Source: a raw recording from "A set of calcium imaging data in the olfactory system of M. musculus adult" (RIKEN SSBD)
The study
In vivo two-photon GCaMP imaging of the adult mouse olfactory system (sensory neurons, their axon terminals in the bulb, mitral/tufted cells), comparing activity during nasal airflow and during odors at several dilutions.

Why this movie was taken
It is one trial of a concentration series that also includes blank and valeraldehyde-mixture trials. The mouse is tracheotomized and artificially sniffed, one cycle per 0.6 s (inferred). GCaMP3 reports calcium in mitral/tufted cells, probably dendrites in glomeruli (inferred). Odor: mixture containing benzaldehyde, 1:100 (inferred from the file label; proportions unknown). Stimulus times are not recorded; onset at about 55 s is inferred from signal timing in sampled trials of the series. Both panels show the same 509 x 24 µm strip, 0.66 µm per displayed pixel. Top: fluorescence, fixed contrast, lightly smoothed. Bottom: dF/F against the mean of 48-53 s, 4 µm blur: black no change, red +30%, yellow +80%, white +150% or more, blue -25%, cyan -50%. 207 frames, 0.106 s apart, each the mean of 3 scans, from 48.0 to 69.8 s of a 73 s recording. No motion or bleaching correction, so tissue shifts can also appear as colour; detector offset is not subtracted.

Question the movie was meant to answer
Does mitral/tufted calcium signal change during this odor trial, and if so where, when and in which direction?

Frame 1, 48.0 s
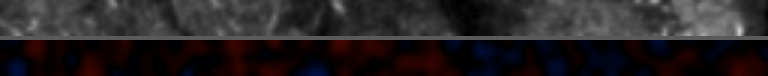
Mitral and tufted cells, the output neurons of the olfactory bulb, are at rest here, about 7 s before the inferred odor onset. Each cell typically sends an apical dendritic tuft into one glomerulus, where axons of sensory neurons sharing one receptor type release glutamate onto it. Periglomerular and short-axon cells shape that input, and granule cells inhibit the lateral dendrites deeper down, so an odor can either excite or suppress a given glomerulus's output cells. GCaMP3 reports the resulting calcium, which enters through voltage-gated channels and NMDA receptors.

The strip is long enough to cross several glomeruli, and the mottled patches of neuropil with bright fine processes are probably their dendritic tufts. The dark gaps between them may be blood vessels or poorly labelled tissue. The brighter patch near one end could reflect stronger expression or higher resting calcium; one frame cannot separate these.

Against the baseline, the cells show only weak, scattered rises and falls that do not fill any whole patch, more like noise or slight tissue movement than coordinated firing. Artificial sniffing continues and could itself drive activity, since sensory neurons also respond to airflow. The benzaldehyde mixture will test which glomeruli depart from this state, and in which direction.

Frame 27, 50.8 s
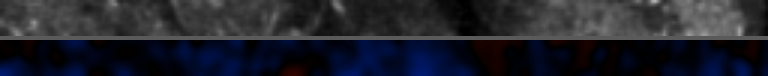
The mitral and tufted cells are still at baseline, with no sustained calcium change, but that baseline pulses. Across most of the strip the signal rises and falls every 0.6 s, cresting near 48.1, 48.7, 49.3, 49.9 and 50.5 s, so I would revise the earlier reading of purely scattered noise. The swing is small, about 5% either way on average, largest in the dim neuropil and barely present in the brightest patch.

The period is that of the artificial sniff, so glutamate released by airflow-driven sensory axons is a plausible source; sensory neurons are known to fire to airflow itself (PMC13116878). The blank trial pulses the same way, so no odor is needed. The broad patch beyond the dark gap crests about 0.1 s after the dimmer half, which is why it is slightly down at 49.8 s while the dimmer half is up, and argues against a simple change in illumination. Tissue movement may add to the rhythm, although sideways shifts between crest and trough are under 0.1 µm. An odor response must outlast or exceed these swings.

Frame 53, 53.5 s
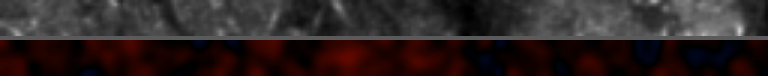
The mitral and tufted cells still show no sustained response, and their tufts keep pulsing once per sniff. Crests follow one another at about 51.1, 51.7, 52.3, 52.9 and 53.5 s, with no growth from one to the next. The 53.5 s crest is clearest in the dim neuropil beside the dark gap, about 6% on average, while the brightest patch stays flat. It is no larger than crests seen there earlier and comes about 1.5 s before the inferred onset, so it is not an odor response.

So regular a beat strengthens the case for airflow-evoked glutamate release from sensory axons, with GCaMP3 partly following each cycle. In mitral/tufted tufts of other mice, GCaMP3 does show inhalation-coupled signals, though weaker than a voltage sensor (PMC4429559). Unequal swings in neighbouring glomeruli would then reflect unequal sensitivity of their receptors to airflow. Airflow-linked tissue movement would keep the same timing, but the brightest patch hardly pulses, which a shared displacement would not readily explain.

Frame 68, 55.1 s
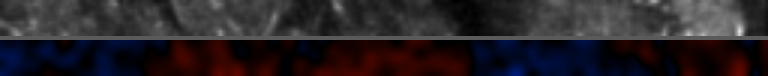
The mitral and tufted cells keep their sniff rhythm until about 55 s, then begin to leave it. Much of the neuropil crests near 53.5, 54.1 and 54.7 s and dips near 53.8, 54.4 and 55.0 s, the same 0.6 s beat as before and no larger.

The falls do not by themselves point to tissue movement. The dim neuropil beside the dark gap goes from about 6% above to 7% below baseline in 0.3 s, half a sniff; GCaMP3 decay constants near 150 ms have been reported from high calcium (PMC4429559), so calcium clearance could follow at this pace. Movement may still contribute.

At 55.1 s the dim neuropil and the adjoining patch turn up by about 5%, while the broad patch beyond the gap and the opposite end stay slightly down. The rise is small, but it comes roughly 0.2 s ahead of the next expected crest. It could therefore be the first glutamate input of an odor sniff reaching particular glomeruli, and would have to persist.

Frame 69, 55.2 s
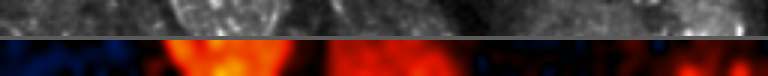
The mitral and tufted cells of two glomeruli have probably begun responding to the odor, because their calcium signal jumps within about 0.1 s. The stronger patch rises about 45% and fills a compartment with a sharp curved edge. Its neighbour, the dim neuropil beside the dark gap, rises about 25%. Each is about 75-85 µm across, a typical size for a mouse glomerulus, and the quiet strip between them fits a glomerular border.

Tissue movement explains this poorly: the curved processes brighten in place, and the rise exceeds every earlier swing. Sensory axons carrying a sniff of odor probably release glutamate almost synchronously, depolarizing all the tufts in a glomerulus together and opening their calcium channels.

The strong patch stays flat in the blank trial, so its response is likely to be odor-driven. The dim neighbour also rises in the blank, but later and less steeply, so part of its excitation may come from airflow or switching at the start of delivery.

The brightest patch rises only in spots, and the broad patch beyond the gap is still near baseline. Persistence is untested.

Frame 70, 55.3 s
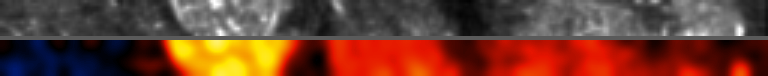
The tufts of a third glomerulus, or group of glomeruli, now join the response, about 0.1 s behind the first two. The broad patch beyond the dark gap goes from near baseline to about 25-30% above it, and its fine processes brighten in place, which argues against a sideways shift. An axial shift remains possible, though the rise is several times larger than earlier swings.

The strongest glomerulus climbs to about 70%, so calcium is still entering or GCaMP3 is still catching up, while its dimmer neighbour gains little. Inhalation-linked glutamate input reaches different glomeruli with different latencies in other mice (PMC8059884). Here the stagger could reflect receptor affinity, odor arrival in the epithelium, or a weaker signal becoming detectable later.

The brightest patch remains spotty. The neuropil at the opposite end stays slightly below baseline. In the blank trial it is already about 10% up at this moment, so its airflow-linked rise is missing here; the odor may be holding it back through inhibition or weaker input.

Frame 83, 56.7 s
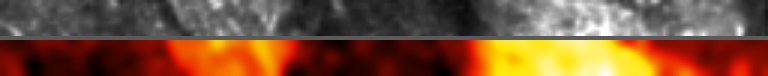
The mitral and tufted tufts of different glomeruli now follow different time courses, so the odor response is redistributed instead of simply growing. The broad patch beyond the dark gap climbs to about 110% by 55.9 s and 120% by 56.5 s. This sustained rise makes the axial shift I allowed for an unlikely main cause. Its sharp oblique border with the brightest patch, which gains only about 20-30%, suggests separate glomeruli.

The first strong responder peaks near 100% at 55.7-55.8 s and falls to about 50% by 56.7 s; its dim neighbour peaks near 35% and returns close to baseline. Sensory-axon adaptation, presynaptic inhibition by periglomerular cells, or lateral inhibition from the late glomerulus could each explain this.

The early pair swells at 55.7 and again at 56.3 s, and the late glomerulus about 0.1 s after the first responder, matching the 0.6 s sniff. The opposite end turns positive, reaching about 14% at 56.6 s, beyond any of its baseline crests. In the blank trial it had risen about 1 s earlier, so the odor seems to delay this region's airflow-linked excitation, not to abolish it.

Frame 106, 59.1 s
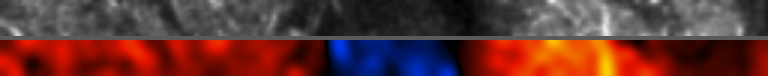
Mitral and tufted dendrites in the dim glomerulus beside the dark gap, among the first excited, have probably now become suppressed. Their calcium signal slips below baseline by about 57.9 s and deepens to about 11% below on average by 59.1 s, while its sniff rhythm flattens out. That loss of rhythm argues against movement alone, because neighbouring tissue keeps pulsing. In the blank trial this glomerulus stays excited and rhythmic at these times, so the suppression is probably odor-specific. Weaker sensory input, periglomerular inhibition or lateral inhibition could each cause it.

The late glomerulus crests near 120% at 57.0 s, then declines sniff by sniff to crests near 65% at 58.8 s, with one process holding out longer. The first responder declines too, from crests of about 65% to 45% and troughs of about 35% to 20%. Both are driven once per sniff throughout, so the decay looks like adaptation of a rhythmic input.

The opposite end grows as they fade, with a crest every 0.6 s rising from about 20% to 30%. This is sustained, sniff-locked excitation.

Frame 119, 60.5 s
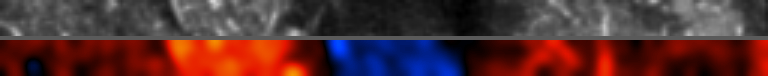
The mitral and tufted dendrites of two glomerular regions are now active at different phases of the sniff. The first strong responder crests near 40% at 59.3, 60.0 and 60.5 s. The opposite end crests near 30% at 59.5 and 60.2 s, about 0.2 s later, or a third of a cycle. In the blank trial the two regions crest nearly together, so the odor has probably moved the first responder's activity earlier in the sniff.

Glomeruli differ in the latency of their inhalation-linked glutamate input, depending on the odor (PMC8059884), and local inhibition could add to the difference. The suppressed glomerulus does not pulse at all and the brightest patch barely does, which argues against a shared tissue movement as the cause.

The suppressed glomerulus sinks slightly, from about 11% to 13% below baseline, as tonic inhibition or lost input would predict. The late glomerulus decays from crests near 45% to about 17% by 60.5 s, still rippling with the sniff, so its excitation is ending while the first responder's persists.

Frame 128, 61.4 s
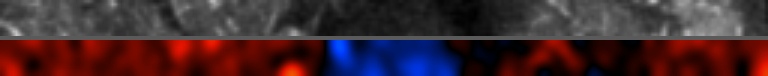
The tufts of the first responding glomerulus are driven once per sniff. Their calcium signal drains from about 38% at 60.5 s to near 13% by 60.9 s, jumps back to about 35% at 61.1 s, then falls again. The fast rise and slower stepwise fall resemble a burst of glutamate input followed by calcium clearance, which favours a calcium rhythm over tissue movement.

The opposite end crests at 60.7 and 61.2 s, again 0.1-0.2 s after the first responder, as later sensory input or a brief inhibitory delay could produce. A compact structure at the first responder's edge, perhaps a cell body, stays near 40% without clear cycling, probably reflecting slower calcium clearance.

The suppressed glomerulus holds about 13-14% below baseline, unmodulated, so inhibition or lost input persists. The late glomerulus drops to about 5%, its vertical process returning to baseline, so its odor excitation has run down almost completely.

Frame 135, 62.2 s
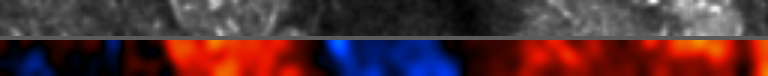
The mitral and tufted dendrites in the brightest glomerulus, only modestly engaged by the early response, are now probably being excited. Their calcium signal climbs steadily from about 11% at 61.4 s to 30% on average by 62.2 s, and near 50% in one part. It barely dips while the first responder cycles, so movement is a weaker explanation. In the blank and dilute-odor trials activity drops abruptly near 61.4 s, so odor delivery probably ends about then, and an offset response or release from inhibition is the likelier cause. The concentrated valeraldehyde trial shows the same late climb here.

The opposite end loses its drive at the same moment: crests of 20-25% shrink to about 9% at 61.9 s, and it is back at baseline by 62.2 s.

The late glomerulus stays near 5%, except for one oblique process, then rises to about 20% at 62.2 s as the first responder also rises. This could be shared sniff input or the start of renewed excitation. The first responder still fires up once per sniff, near 61.7 and 62.2 s. The suppressed glomerulus remains about 14% down, so none of this reaches it.

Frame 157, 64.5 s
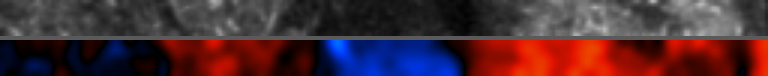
The mitral and tufted tufts of the late glomerulus are excited again, now in a strong once-per-sniff rhythm. Their calcium signal crests near 42% at 62.8 s and 47-48% at 63.4 and 64.0 s, with troughs near 20% between, and spreads into the dim flank by the dark gap. Odor-offset rebound, release from inhibition or returning airflow drive could explain this. The concentrated valeraldehyde trial has no such second excitation in this glomerulus, so it is not a fixed consequence of stimulus offset.

The first responder also crests every sniff, near 47% at 62.3 s and 38-42% at 62.9, 63.4 and 64.1 s. The late glomerulus now rises slightly ahead of it, by up to 0.1 s: at 63.3 s it is already high while the first responder is only starting up. During its first excitation it lagged, so its input or local inhibition has changed phase.

The opposite end keeps small crests of about 10% each sniff, after the other two. The brightest glomerulus eases from about 30% to 13-15%, making its recruitment transient. The suppressed glomerulus stays about 15% down, still unmodulated.

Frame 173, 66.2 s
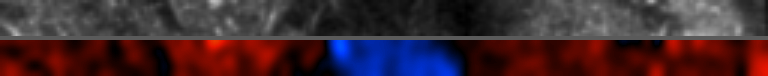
The mitral and tufted tufts of the late glomerulus are losing their second excitation, while the first responder keeps its once-per-sniff drive at nearly full size. The first responder crests near 33-34% at 64.7, 65.3 and 65.9 s, with troughs near 15% between, so its sensory input shows little further adaptation. The late glomerulus crests near 40% at 64.6 s, then 36% and 29%, with troughs near 10-15%. It reaches each crest with the first responder or just before it, so the two glomeruli now share almost the same phase of airflow or odor input.

The opposite end makes a crest of about 10-13% every sniff, roughly 0.2 s after the first responder; it is weak but regular. The brightest glomerulus settles to roughly 10-15%, as its recruitment ends.

The suppressed glomerulus stays about 16% down, deeper at one corner. Its borders are fixed and its rhythm is gone, while the tissue has shifted only about 1 µm. The concentrated valeraldehyde trial shows the same loss, whereas the blank keeps its rhythm. Lasting inhibition or lost sensory drive therefore explains it better than slow focus drift.

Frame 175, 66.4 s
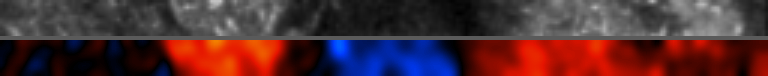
The mitral and tufted tufts of the first responder and the late glomerulus are excited together by what is probably the next sniff. Within 0.2 s, the first responder's calcium signal climbs from about 16% to 35% and fills its compartment up to the curved border. The late glomerulus goes from about 10% to 26%. The rise falls on the expected 0.6 s beat, so the late glomerulus's low value at 66.2 s was a trough. Its crest is nonetheless smaller than the last, so its second excitation is still waning, whereas the first responder matches its recent crests and its drive is not running down.

The opposite end slips from about 8% above baseline to near baseline as the others rise. This fits its later phase and argues against a uniform tissue shift. The brightest glomerulus barely changes, and the suppressed one stays about 16% down, so this shared drive still bypasses it.

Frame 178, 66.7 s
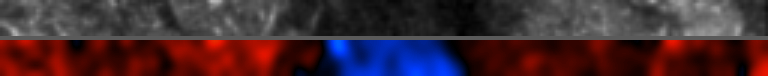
The tufts in this field wind down from the shared sniff in sequence. The late glomerulus goes first: its calcium signal falls stepwise from about 26% at 66.4 s to 8% by 66.7 s. The first responder holds near 33% until 66.5 s before draining to about 18%. The late glomerulus led slightly on the way up in recent sniffs too, so it now appears to receive its input a little earlier. It takes about 0.2 s to halve, a pace GCaMP3 could follow, given decay constants near 150 ms reported from high calcium (PMC4429559).

The opposite end climbs from around baseline to about 13% at 66.6 s as the others fall, lagging the first responder by about 0.2 s. Later sensory input or early-phase inhibition could set that delay.

The brightest glomerulus stays near 7-13%, and the suppressed one 16-17% down, unmoved through the whole cycle.

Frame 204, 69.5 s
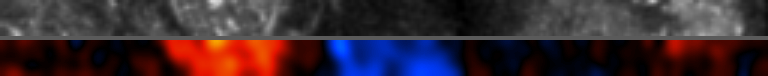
The mitral and tufted tufts of the late glomerulus gradually drop out of the shared sniff drive. Their calcium signal still crests near 16% at 66.9 s and 11% at 67.6 and 68.1 s, then shrinks to a few percent and settles around baseline by 69 s. The first responder, by contrast, crests at about 35-38% every 0.6 s, through 69.4 s, with troughs near 20%. This decoupling argues against whole-field movement and suggests the second excitation has ended.

The first responder's tufts are therefore driven undiminished about 14 s after the inferred onset, by lingering odor or strengthened airflow input. In the dilute valeraldehyde trial this glomerulus falls back soon after delivery seems to stop, so lingering of a strong stimulus is plausible. The opposite end crests at 12-13% about 0.2 s after each of these crests, so its phase lag persists.

The suppressed glomerulus remains 16-17% down, without rhythm or recovery. Lasting inhibition and lost sensory drive cannot be separated here. The brightest glomerulus keeps only a small residual rise.

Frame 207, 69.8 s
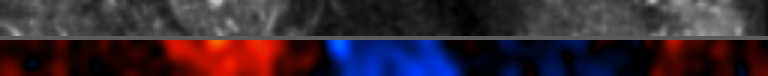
The first responder's mitral and tufted tufts come off their last sniff crest as the recording ends. Their calcium signal falls from about 34% at 69.5 s to 20% by 69.7 s, then begins to recover at 69.8 s, while one compact structure, perhaps a cell body, stays higher. The opposite end rises to about 10% during the fall and sinks back as the first responder recovers, so its lag persists. Fine processes in the first responder dim with the signal but stay in place and keep their pattern, so the rhythm is mainly a change in calcium signal; a small movement component remains possible.

The late glomerulus sits at or slightly below baseline, too weakly to call inhibition. The suppressed glomerulus, briefly excited early, ends about 16% down without recovery.

The trial probably evoked glomerulus-specific responses from about 55.2 s: sustained and transient excitation, and a lasting decrease that is more likely lost sensory drive or inhibition than focus drift.

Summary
Mitral and tufted cells gather sensory-axon glutamate through dendritic tufts in glomeruli, while local inhibitory circuits shape their output. GCaMP3 reports the resulting calcium. From 48.0 to 55.0 s most tufts pulsed by about 5% every 0.6 s with the artificial sniff, as they also do in the blank trial. At 55.2 s two glomerulus-sized compartments brightened within about 0.1 s. The first responder reached about 100% at 55.7-55.8 s, then kept cycling with the sniff until 69.8 s. Its dim neighbour, beside the dark gap, reached about 35%, fell below baseline by 57.9 s, lost its rhythm and stayed about 13-17% down from 60 s. The broad patch beyond the gap rose about 0.1 s later, to 110-120% at 55.9-57.0 s, faded to about 5% by 61.4 s, cycled again with crests of 40-48% at 62.8-64.6 s, and returned to baseline by about 69 s. The brightest patch gained up to 30% early and again near 62 s, then faded. The opposite end was held down at first, then showed sniff-locked crests of up to 30% until 61.4 s and about 10% after.

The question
Yes for the signal, probably for the odor. Mitral/tufted calcium signal clearly changes, in a pattern specific to glomeruli. Excitation begins at 55.2 s in the first responder and its dim neighbour, and about 0.1 s later beyond the gap. The first responder and the patch beyond the gap show no such rise in the blank trial. The dim neighbour and the opposite end do rise in the blank, from about 55.3 to 61.4 s, so their excitation may partly be airflow or switching at delivery. The dim neighbour's decrease repeats with concentrated valeraldehyde mixture, whereas in the blank the signal falls only slightly everywhere and keeps its rhythm. It is therefore unlikely to be focus drift, but inhibition and lost sensory drive are not separated. Stimulus times remain inferred, and this is one trial. Percentages are averages over each region and approximate, because detector offset remains.

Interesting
1. The dim glomerulus switches from excitation (55.2 s) to lasting decrease (57.9-69.8 s) and loses its sniff rhythm. High confidence in the sequence, low in the mechanism. In other mice, suppressed mitral/tufted calcium nearly always came with suppressed glutamate input (PMC8059884), which favours lost drive over inhibition of the tufts themselves. Imaging glutamate in this glomerulus, or local GABA-receptor block, would test it.

2. The opposite end crests about 0.2 s after the first responder (59.3-69.7 s). In the blank the two crest nearly together, so the odor seems to advance the first responder while the opposite end keeps its airflow phase. Moderate to high confidence in the lag, since sideways shifts within a sniff are about 0.1 µm or less; an axial component is not excluded. Recorded airflow, faster imaging and altered sniff rates would test it.

3. The late glomerulus is excited again from 62.2 s, just after delivery probably ends (about 61.4 s), and now crests with or slightly before the first responder, not after it. High confidence in the rise, low in its cause. The brightest patch's second rise recurs with concentrated valeraldehyde, but this one does not. Varying odor duration would show whether it follows offset; imaging sensory axons would show whether it is inherited from input.

